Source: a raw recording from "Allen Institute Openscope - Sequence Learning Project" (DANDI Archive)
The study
Head-fixed mice on a running wheel passively watch three 2 s greyscale natural movie clips (A, B, C) during two-photon imaging of four visual cortical areas at two depths each. Random-order sessions come before and after training with repeated A-B-C. The project asks whether cortical neurons come to predict a learned sequence, and whether this is common to several areas.

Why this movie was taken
One of many recordings, not chosen for its content. It is from the random-order block after 500 A-B-C repeats (two earlier training sessions), 66 min in. Awake female, 148 days, Cux2-CreERT2;Camk2a-tTA;Ai93; GCaMP6f in upper-layer excitatory neurons brightens when a cell fires. Posteromedial visual cortex (PM), 271 µm deep, single plane. Left: fluorescence. Right: dF/F against each pixel's clip median, 0 to 51%; flickering speckle is noise. 142 frames, about 0.42 s apart, each averaging 4 raw frames; motion-corrected, smoothed; 1.2 µm pixels. Onsets every 2 s from 0.8 s (-: grey): - C A - A - A - A - A C C B - B B - B C A A - C C C - C A C. Running: mainly about 15-24 s and 51-59 s, up to about 30 cm/s; brief slow movement near 0 and 30-36 s.

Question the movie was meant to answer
Which cells, if any, change brightness, when, and is there any relation to clips, grey screen or running?

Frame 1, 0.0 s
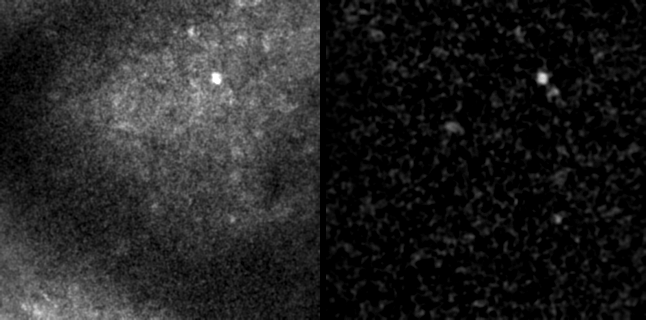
This is a sheet of upper-layer excitatory neurons in PM, a higher visual area that receives input from primary visual cortex and from feedback and arousal pathways. When one of these cells fires, calcium enters through voltage-gated channels and GCaMP6f brightens, then fades over several hundred milliseconds. In this mouse line and at this scale, most isolated single spikes go undetected (PMC8060029), so visible events are mainly bursts. The recording asks whether individual cells follow clips A, B or C, grey screen or locomotion. With random order after A-B-C training, a response could reflect the image itself or an expectation left by the previous clip.

Most of the population is quiet now. One compact, soma-sized cell stands far above its own median, so it has probably just fired a burst. It is also the brightest object in raw fluorescence, which may partly be its usual level. A weaker neighbour beside it, and a few faint patches elsewhere, may be less active cells or processes. The hazy glow is mostly neuropil, meaning labelled dendrites and axons; the broad dark zones are probably shadowed by overlying vessels or weakly labelled. The screen is already grey, and the entry at 0.8 s only continues it, so no image has just changed. The mouse is moving slightly; arousal or spontaneous firing could drive this cell, but one frame cannot assign a cause.

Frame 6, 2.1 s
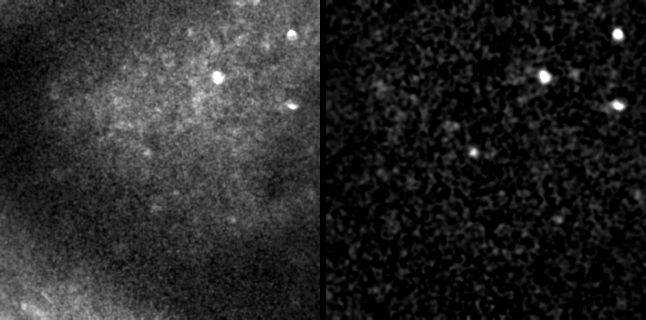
A few scattered neurons fire one after another during continuous grey, while the rest of the population stays near baseline. The first cell's calcium ebbs until about 0.8 s, as expected if its initial burst was ending, then climbs again to a higher level by 2.1 s, so it has probably fired anew. A cell near the field edge, silent at 0.8 s, is intensely bright by 1.3 s, stays so at 1.7 s and is now fading. That fast rise and slower fall suggests a brief burst followed by calcium clearance. An upper neuron rises from 0.4 to 1.3 s and is gone by 1.7 s, while a small cell near the margin of the main patch stays weakly active. Another edge cell starts faintly at 1.7 s and is strong now, and a weaker one has just appeared.

The 0.8 s entry is grey following grey, so no image disappears and the burst at 1.3 s cannot be a response to an image ending. The mouse moves slowly in these seconds, so arousal could raise firing in several cells. The staggered timing argues against one shared, time-locked drive, and spontaneous firing fits equally well.

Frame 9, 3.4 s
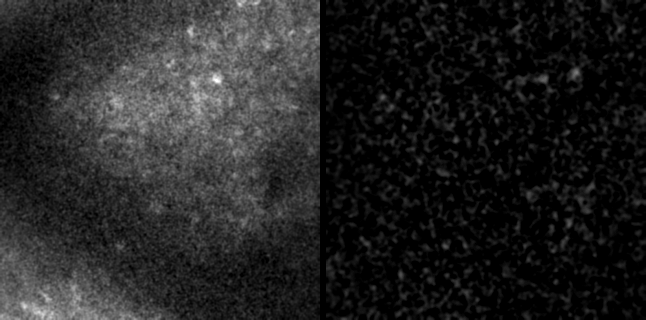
The grey-period burst of activity dies away, and clip C, on since 2.8 s, has recruited no clear new cell by 3.4 s. One more neuron, not far from the first cell, joined before the clip: faint at 2.1 s, it peaked at 2.5 s and then faded. A diffuse patch at the opposite side of the plane rose weakly at the same time, perhaps neuropil or out-of-focus cells. The edge cell that burst at 1.3 s had almost cleared by 2.5 s, while the other edge cell stayed strong until 2.9 s and was gone by 3.4 s.

The first cell was already beginning to decline at 2.5 s, so C did not start the decline. Calcium clearance after spiking stopped is enough to explain it. The listed slow movement also ends at about 3 s, so falling arousal could contribute, and C could have suppressed further firing. Visual input should reach PM well within 0.6 s, so a strong, widespread onset response is unlikely here; weak or later firing remains possible.

Even near its median, the first cell remains one of the brightest somata in raw fluorescence, so it has high resting signal, perhaps from strong expression or good focus.

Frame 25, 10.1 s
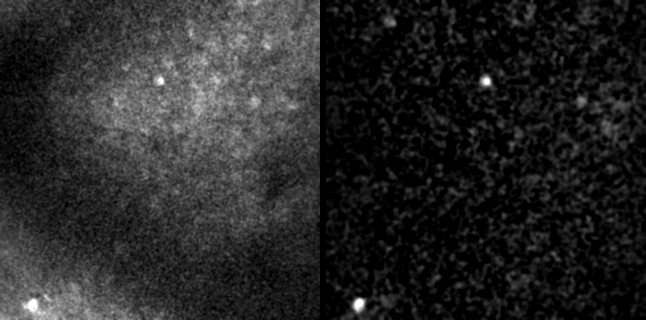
One neuron now becomes a candidate for clip A. It was quiet at 0.7 s into the first A (on at 4.8 s), intensely active near that clip's end at 6.7 s, still strong at 7.2 s and near baseline in grey by 8.0 s. In the second A it rises 0.9 s in and is strong at 10.1 s. A thin process lit up with the 6.7 s burst, probably its dendrite filling with calcium. The late timing suggests tuning to later images in the clip, but two coincidences are weak evidence. No strong running is listed, so running is an unlikely cause.

Other active cells fit A less well. A central neuron was already firing at 4.6 s, late in C, peaked at 5.0 s and rose again at 6.7 s, but is silent now. Both edge cells from the opening grey also fired again: one from 4.6 s, before A, and the other from 5.5 s until 7.6 s, well into the next grey. They can therefore fire with A on the screen and are not specific to grey. A cell in the separate labelled patch, weak at 5.9 s in the first A, is very bright in the second.

The grey onset at 6.8 s started no strong new cell by 8.0 s; what was active then had begun during A. The weak neuron from 8.0 to 8.8 s is a neighbour of the A candidate.

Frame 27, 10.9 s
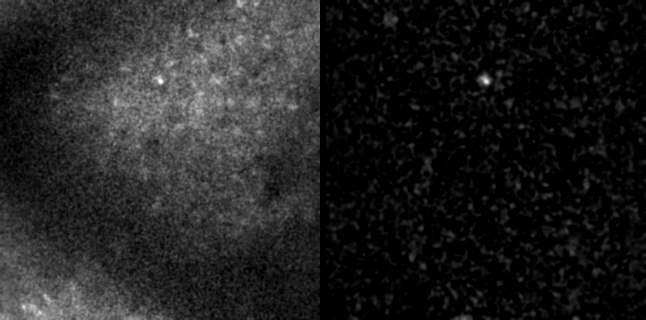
Activity narrows to essentially one neuron as the second clip A ends. The A candidate stays strongly active through 10.5 s, so its calcium is raised across at least the clip's last 0.7 s. It is dimmer by 10.9 s, only 0.1 s into grey, which is too early to credit the grey screen with much of the decline. Less spiking late in the clip followed by calcium clearance is the simpler reading.

The very bright cell in the separate labelled patch falls from about 57% above its median to about 24% within 0.4 s and is nearly gone by 10.9 s. It had therefore probably stopped firing around 10.1 s, while A was still playing. More than halving in 0.4 s is ordinary GCaMP6f clearance after a brief burst, so no tissue movement is needed to explain it. The faint cell and surrounding haze seen at 10.1 s also fade before grey. No strong new cell joins at this onset, but 0.1 s is too short to rule out a response.

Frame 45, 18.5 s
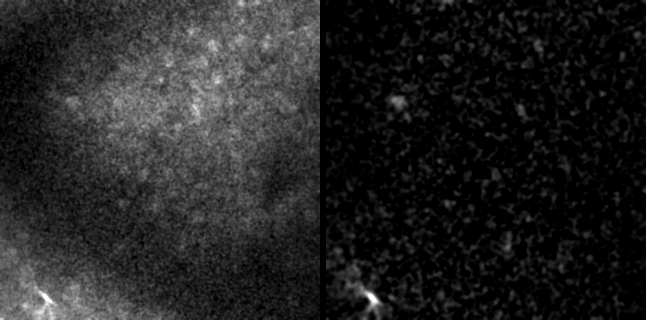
Several neurons fire together as the mouse starts to run and the screen turns grey, but most of the population is not recruited. The first cell, silent since early C, is intense at 15.1 s and fades until about 17.2 s. With it rise a cell far across the plane (strongest at 16.0 s), the small margin cell and two or three weaker ones. Three of these had also been active in the opening grey, when the mouse moved slowly. Grey began at 14.8 s and running at about 15 s, so either could be the trigger. In other recordings from PM, running raises activity in some neurons and lowers it in others (PMC8967903).

Clip A does not drive its candidate reliably. It is weak from 13.9 to 14.7 s, late in the third A, and dark at 18.5 s, 1.7 s into the fourth; running or chance could explain the loss.

Other neurons take turns. An edge cell is strong from 11.4 to 12.6 s, beginning within about 0.6 s of the change from A to grey, and clears in the third A. A neighbouring pair follows at 14.3-14.7 s, late in that A. One neuron bursts briefly at 17.7 s, 0.9 s into the fourth A. Now a branched structure in the separate labelled patch is strongly active, probably a neuron with calcium filling its dendrites.

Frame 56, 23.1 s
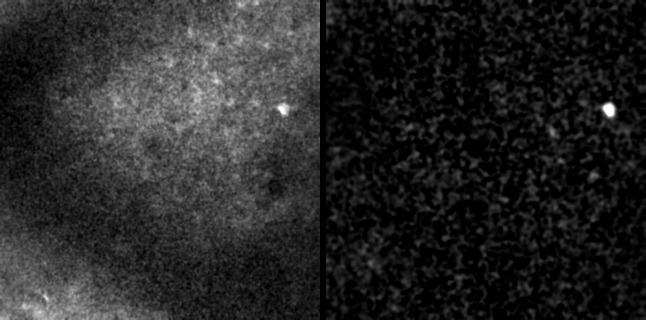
Activity stays sparse and passes between neurons, even though the mouse is probably still running. The branched neuron in the separate labelled patch reaches its widest and brightest signal at 18.9 s, when calcium spreads along several branches, only 0.1 s into grey. It then contracts through 19.4 and 20.2 s and is back near its median by 21.0 s. It was already active late in A, so grey cannot have started this event. The branches lose their signal before the thick central part, as expected if spiking stopped and calcium cleared from thin processes first. It also ends while running is still listed.

The fifth A (from 20.8 s) brings only scattered weak cells at 21.5 s and a different one at 22.3 s. No neuron is strongly active 1.5 s into the clip, which further weakens the proposed A candidate. A weak cell at the edge of the main patch does appear late in both the fourth and fifth A, but its signal is close to the noise.

By 23.1 s another neuron, next to one of the opening edge cells, is intensely active, having been dark at 22.3 s. Clip C began 0.3 s ago, so it may be an onset response, but late A or spontaneous firing fits too.

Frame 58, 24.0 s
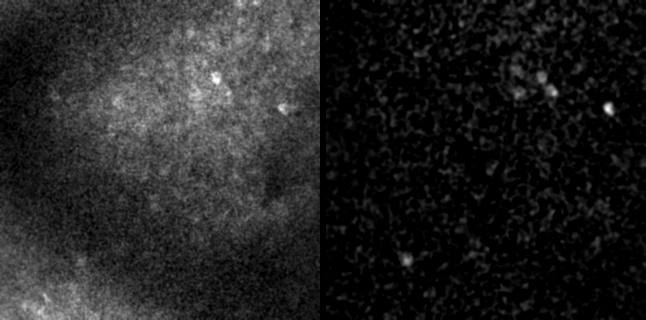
Five neurons become modestly active within the first second of clip C, while the cell that was intense at its onset declines. That cell's signal shrinks at 23.6 s and weakens further by 24.0 s, so its strongest firing was probably brief and is now giving way to calcium clearance. It did not fire strongly throughout C.

Four neighbouring somata in the main patch emerge at 23.6 s. The clearest is the first cell, active for the third time; it fades slightly by 24.0 s as the soma beside it strengthens, and the other two stay faint. The first cell looks very bright in raw fluorescence for only a modest rise because its resting signal is high. A separate cell near the other labelled patch rises at 23.6 s and weakens slightly.

Their shared timing, about 0.8 s into C, could reflect common visual drive, but running is also due to end around now. The silent somata around them do not sharpen, so a focus shift is an unlikely cause. Local coupling among neighbours is also possible.

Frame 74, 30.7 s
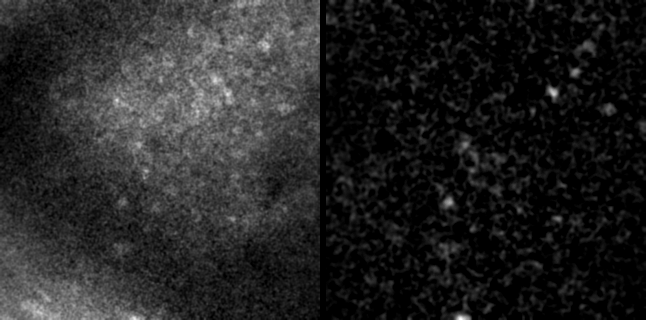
The repeat of clip C does not bring back the group seen in the first C. By 0.4 s into it (25.2 s) nearly every cell is near its median. A new cell near the patch edge peaks at 25.7 s, 0.9 s in, and only one faint member of the four neighbouring somata returns at 26.1 s. C therefore probably drives no reliable ensemble here.

Clip B recruits a few structures. An upper-edge soma brightens modestly at 27.3 s, 0.5 s in, together with a thin branch at the same edge, probably a dendrite. The cell in the separate labelled patch that was bright in the second A is active again from 27.8 to 28.6 s, so it is not specific to A.

The edge cell that fired after A gave way to grey at 10.8 s fires again: it is strong by 29.0 s, within about 0.2 s of B giving way to grey, and stays active to 30.7 s. Two events make it a candidate for grey or image offset, although it was silent in the intervening greys (14.8 and 18.8 s), when the mouse was running.

Several scattered cells are now modestly active, just before the next B. They include one of the four somata, the small margin cell, the neuron that burst at 17.7 s and, weakly, the cell intense at the first C's onset, so none is specific to C. Little movement is listed yet; spontaneous co-activation or a slight focus change near the patch margin could explain it.

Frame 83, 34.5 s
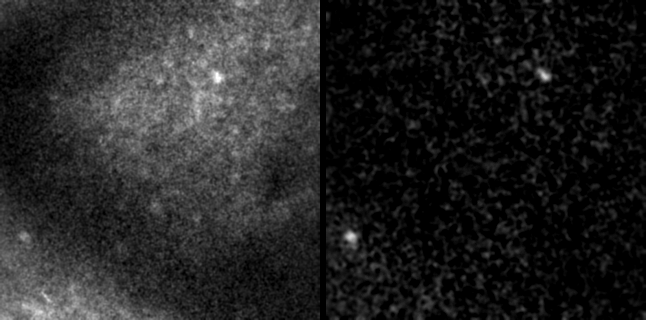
The upper-edge neuron again fires at the start of clip B, now strongly, and weakly at B's immediate repeat. Faint just before B (on at 30.8 s), it is intensely active by 31.1 s, still strong at 32.0 s and near its median by 32.8 s, which suggests a burst near onset and then calcium clearance. In the second B (on at 32.8 s) it brightens again to nearly 20% at 33.2-33.7 s. With its modest rise at 27.3 s, it has now followed three B onsets out of three, at very different strengths. Adaptation could weaken the immediate repeat. The thin branch at the upper edge also lights again at 31.6 s, 0.8 s into B as before, but not in the repeat.

The edge cell that is a candidate for grey or image offset shrinks by 31.1 s and is gone by 32.0 s, as B replaces grey. Most of the scattered weak cells fade over the same second, while one of the four somata peaks at 31.1 s.

Other neurons follow in the second B: an edge cell peaks at 33.7 s, then two distant cells are active at 34.5 s, before grey begins. One of these is the first cell. Neither was clearly active at 32.0 or 32.8 s, late in the first B, so neither shows reliable B timing. Slow movement brings no population-wide rise.

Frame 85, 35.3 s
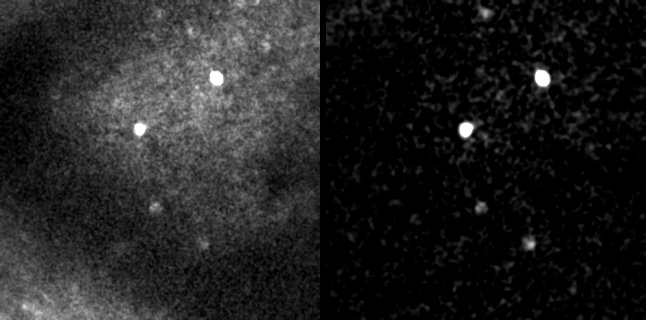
Two neurons in the main patch fire strongly as clip B gives way to grey, while the rest of the population stays near baseline. One is the first cell, now in its fourth bout. It was modestly active at 34.5 s, during B, and is much brighter by 34.9 s, so grey cannot have started its event. The second rises from baseline to intense by 34.9 s, only 0.1 s into grey, so late-B drive or spontaneous firing fits at least as well as grey onset. Both signals broaden further by 35.3 s, suggesting continued spiking into grey. Their brightening in raw fluorescence far exceeds that of other somata, so a focus shift is an unlikely main cause.

The cell near the separate patch fades by 34.9 s and is gone by 35.3 s. A lower-edge neuron appears at 34.9 s and persists, with two weaker cells joining later. The edge cell that fired in two earlier greys has not returned 0.5 s into this one, so it does not respond to every change from image to grey. Slow movement is listed here, as it was in the first cell's opening bout, so arousal could contribute to that cell's firing, but few others join.

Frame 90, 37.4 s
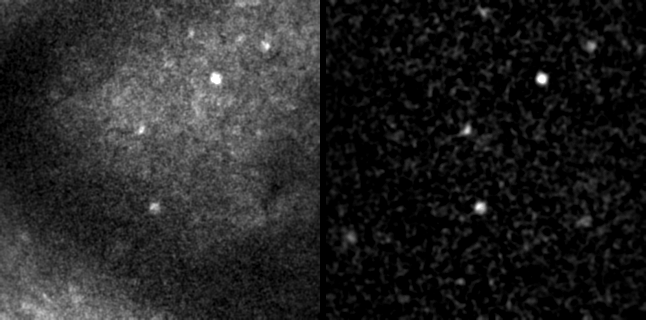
The upper-edge neuron brightens again early in clip B, its fourth B onset out of four, as the two neurons that fired at the last B's end wind down. It is near baseline at 37.0 s and about 23% above its median at 37.4 s, 0.6 s into B (on at 36.8 s). That matches its timing at 27.3 and 33.2-33.7 s, though it is far weaker than at 31.1 s. This makes it the best clip candidate so far: consistent timing, variable strength. In primary visual cortex, repeated movie clips likewise evoke brief episodes whose timing is steadier than their size (PMC8397750).

Of the two winding-down neurons, the second shrinks from 35.8 s, is much weaker by 36.6 s and is fading at 37.4 s; the first cell shrinks more slowly and is still clearly active. Both declines start before B, so B did not trigger them. Raised calcium lasting this long suggests firing continued into grey, although display saturation could hide earlier decay.

The edge cell that fired in two earlier greys stayed dark throughout this one, which counts against a simple grey response. Another soma, weakly active during grey, strengthens at 37.0 and 37.4 s; it was also weakly active early in the B at 30.8 s, so it is a second, weaker B candidate. A further upper-edge cell was active from 35.3 s, before B, and is fading.

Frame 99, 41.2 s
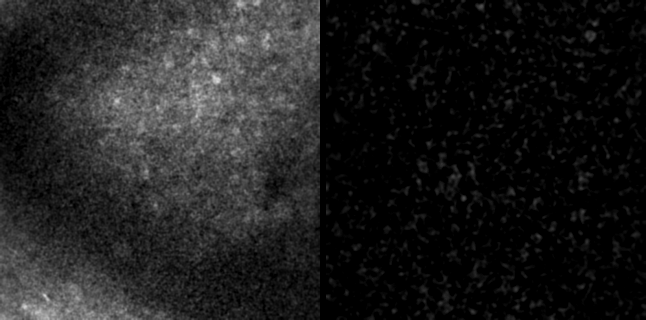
The first cell fires strongly yet again, now during clip C with the mouse still. The most active cell at 37.4 s, it weakens by 37.9 s and is near its median at 38.7 s, still late in B. It starts to rise by 39.1 s, 0.3 s into C, is intense by 39.5 s, then fades through 40.0 and 40.4 s. The rebound from baseline means new spiking, not leftover calcium, but its activity in grey and B as well argues against selectivity for C. With no movement listed, running is not required for this cell to fire. A neighbouring soma follows, peaking at 40.0 s with a thin process nearby, probably a dendrite.

This is the first C after B in the recording, the trained order, so sequence expectation is possible, but one event cannot separate it from image drive or chance.

The cells active early in B dim together by 37.9 s. Each loses about half or more of its signal in that step, which ordinary calcium clearance explains, so their firing probably stopped within the first second of B. A corner cell is active from 40.0 to 40.8 s, late in C, with a few weak cells. All are near baseline by 41.2 s, 0.4 s into A, with no clear onset response.

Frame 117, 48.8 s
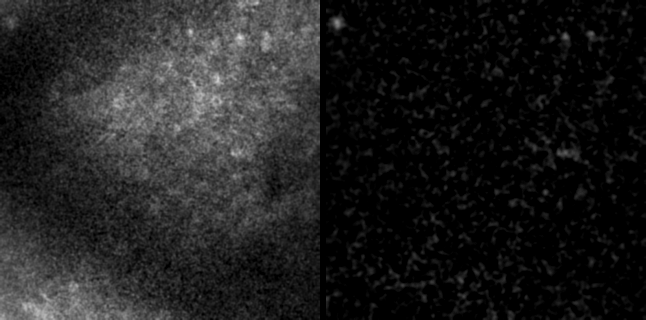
Strong firing stays sparse and changes hands, with no cell clearly tracking a clip. One neuron is intensely active at 42.1-42.5 s, 1.3-1.7 s into clip A, and near its median 1.0 s into the repeat. It is weakly active again at 44.6 s, 1.8 s into that repeat, so a late-A response may have recurred at much lower strength. The first A completed the trained B-C-A order, so expectation could have boosted it, but the cell is also weakly active in grey at 46.3 s and was silent in the earlier A clips, which points as readily to spontaneous firing. A weaker lower-edge neuron is active in both A clips and into early grey.

At the change from A to grey, three other cells become active together. An upper cell is weak by 45.0 s, and by 45.4 s, 0.6 s into grey, the small margin cell and one of the four neighbouring somata are strong. The margin cell had also been active in the opening grey and just after grey began at 14.8 s, so it is a possible grey cell, but it was quiet in most other greys.

A different upper neuron, which also fired at 14.3 s late in an A, is clearly active by 46.7 s, as C begins, and intense at 47.1-47.5 s. Its rise starts too early to credit C alone; it has largely cleared by 48.8 s. The corner cell now coincides with C's repeat onset, too early for a response to it. No running is listed, so these bursts do not need locomotion.

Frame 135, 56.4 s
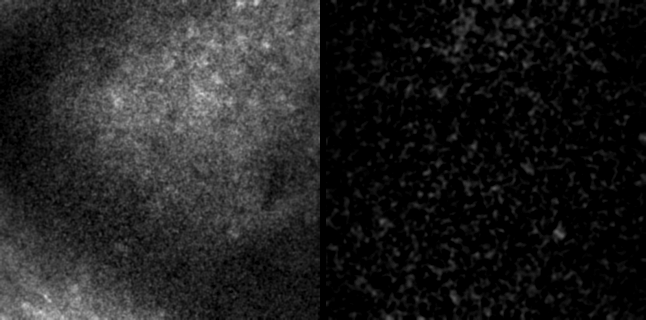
The first cell bursts again as running begins, followed by the upper-edge neuron, but the rest of the population is barely recruited. Activity is very low 1.3 s into the repeated C (50.1 s) and still low at 51.3 s. At 51.7 s, 0.9 s into the third C and within a second of the listed start of running, the first cell is intense and the corner cell strong, with a few weak cells beside them. The first cell dips at 52.6 s, then is intense again from 53.0 s in grey and weak by 55.1 s, so it fired at least twice. Grey did not start the first burst. Movement also accompanied this cell's bouts at 0, 15 and 34.5 s, but not that at 39.5 s, so an arousal link is plausible, not proven.

The corner cell, weak at 49.6 s and strong at 51.7 s, also fired in the C at 38.8 s, and is thus a possible C cell.

The upper-edge neuron that followed all four B onsets is faint at 54.3-54.7 s and intense at 55.1 s, 0.3 s into C. This is its first strong event outside B, so its preference for B is not exclusive; running or activity already under way before C could contribute. It was quiet 0.5 s into the previous C, so C does not drive it reliably. Both neurons have cleared by 56.4 s with C still on. A lower cell seen at 56.0 s is fading.

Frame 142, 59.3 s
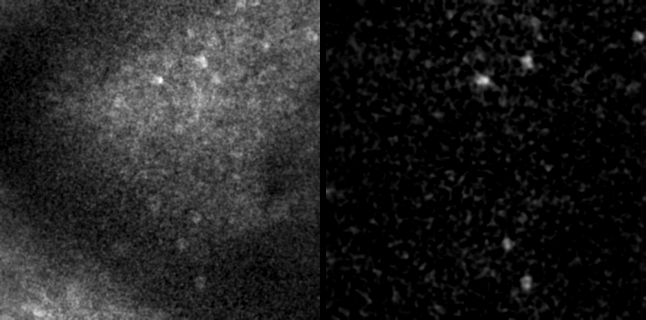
Several neurons fire together early in the last clip C, after a stretch of brief, single-cell events. The strongest rises from baseline at 58.9 s to about 30% at 59.3 s, 0.5 s into C. It lies at the site of the earlier A candidate, so it is probably that cell, now active outside A and without a comparable response to the A just shown. An edge cell and a lower cell become modestly active with it. These could be visual onset responses. This is also the second A-to-C transition, which breaks the trained order. Several cells became active after the first too, but not the same ones, so a mismatch signal is possible but not shown. Running is due to end around now, so arousal could contribute.

An upper neuron is strongly active at 56.8 s, as A begins, so A cannot have started its firing. It clears by 57.6-58.1 s, then is active again by 59.3 s, which requires new spiking. A cell in the separate patch is intense only at 57.2 s, a possible A response. Another lower neuron rises by 58.5 s, before C, peaks at 58.9 s and fades. Most of the population stays near baseline throughout.

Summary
Upper-layer excitatory neurons in PM can be driven by visual input, feedback and arousal. Spikes let in calcium, which GCaMP6f reports as a quick brightening and a slower fade. Throughout, only a few neurons (at most about eight at a time) were active while most stayed near baseline.

In the opening grey, the first cell fired again around 2 s as others joined. It fired in further bouts at 15.1-17 s, 23.6-24 s (modest), 34.5-37.4 s, 39.5 s and 51.7-54.7 s. A cell active late in the first two A clips (6.7, 9.7-10.9 s) was weak in the third and silent in the later ones, then returned in C at 59.3 s. A branched neuron was active from 18.5 to 20.2 s. An edge cell fired after two changes from image to grey (11.4-12.6, 29.0-30.7 s). An upper-edge neuron brightened early in every B.

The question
Largely answered for these cells. The clearest relation is to clip B: the upper-edge neuron rose within a second of all four B onsets (27.3, 31.1, 33.2-33.7, 37.4 s; about 18% to over 50%) but after only 1 of 25 other onsets, at 55.1 s in C. In two earlier recordings of this plane a cell at the same place also favoured B (6 of 18 B onsets, 2 of 40 others), so a variable B preference is likely, not a reliable or exclusive response. The A candidate (first three of eight A clips), the grey candidates and a corner cell active in several late C clips are weaker and could be chance among many cells. Running recruited no broad response. The first cell was active in about half of the frames with listed movement and 14% of those without, but it also fired at rest at 39.5 s, and the earlier recordings show no steady tie to running. The sharpness of silent tissue stayed nearly constant, so focus shifts explain little. Few repeats and missed spikes mean that weak tuning or sequence expectation cannot be excluded.

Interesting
1. The upper-edge neuron follows B onset with steady timing but very variable strength, strongest at 31.1 s. Adaptation, arousal or preceding clip could set the gain. Fairly confident of the preference, unsure what sets the strength. Test: average its response over every B in the session, split by preceding clip and running.

2. The first cell recurs in grey, B and C, often when movement is listed, and in 34.5-37.4 s it overlaps with a second separated neuron firing through grey. It may be an excitable cell driven by arousal. Confident of recurrence, unsure of cause. Test: correlate its activity with finely sampled running and pupil size over the whole session.

3. A branched structure brightened widely at 18.9 s and then contracted toward its thick centre, probably a soma with its dendrites. Back-propagating spikes or dendritic calcium spikes could fill the branches. Moderately sure of its identity, unsure of mechanism. Test: faster, multi-plane imaging of sparsely labelled cells, comparing soma and dendrite timing.

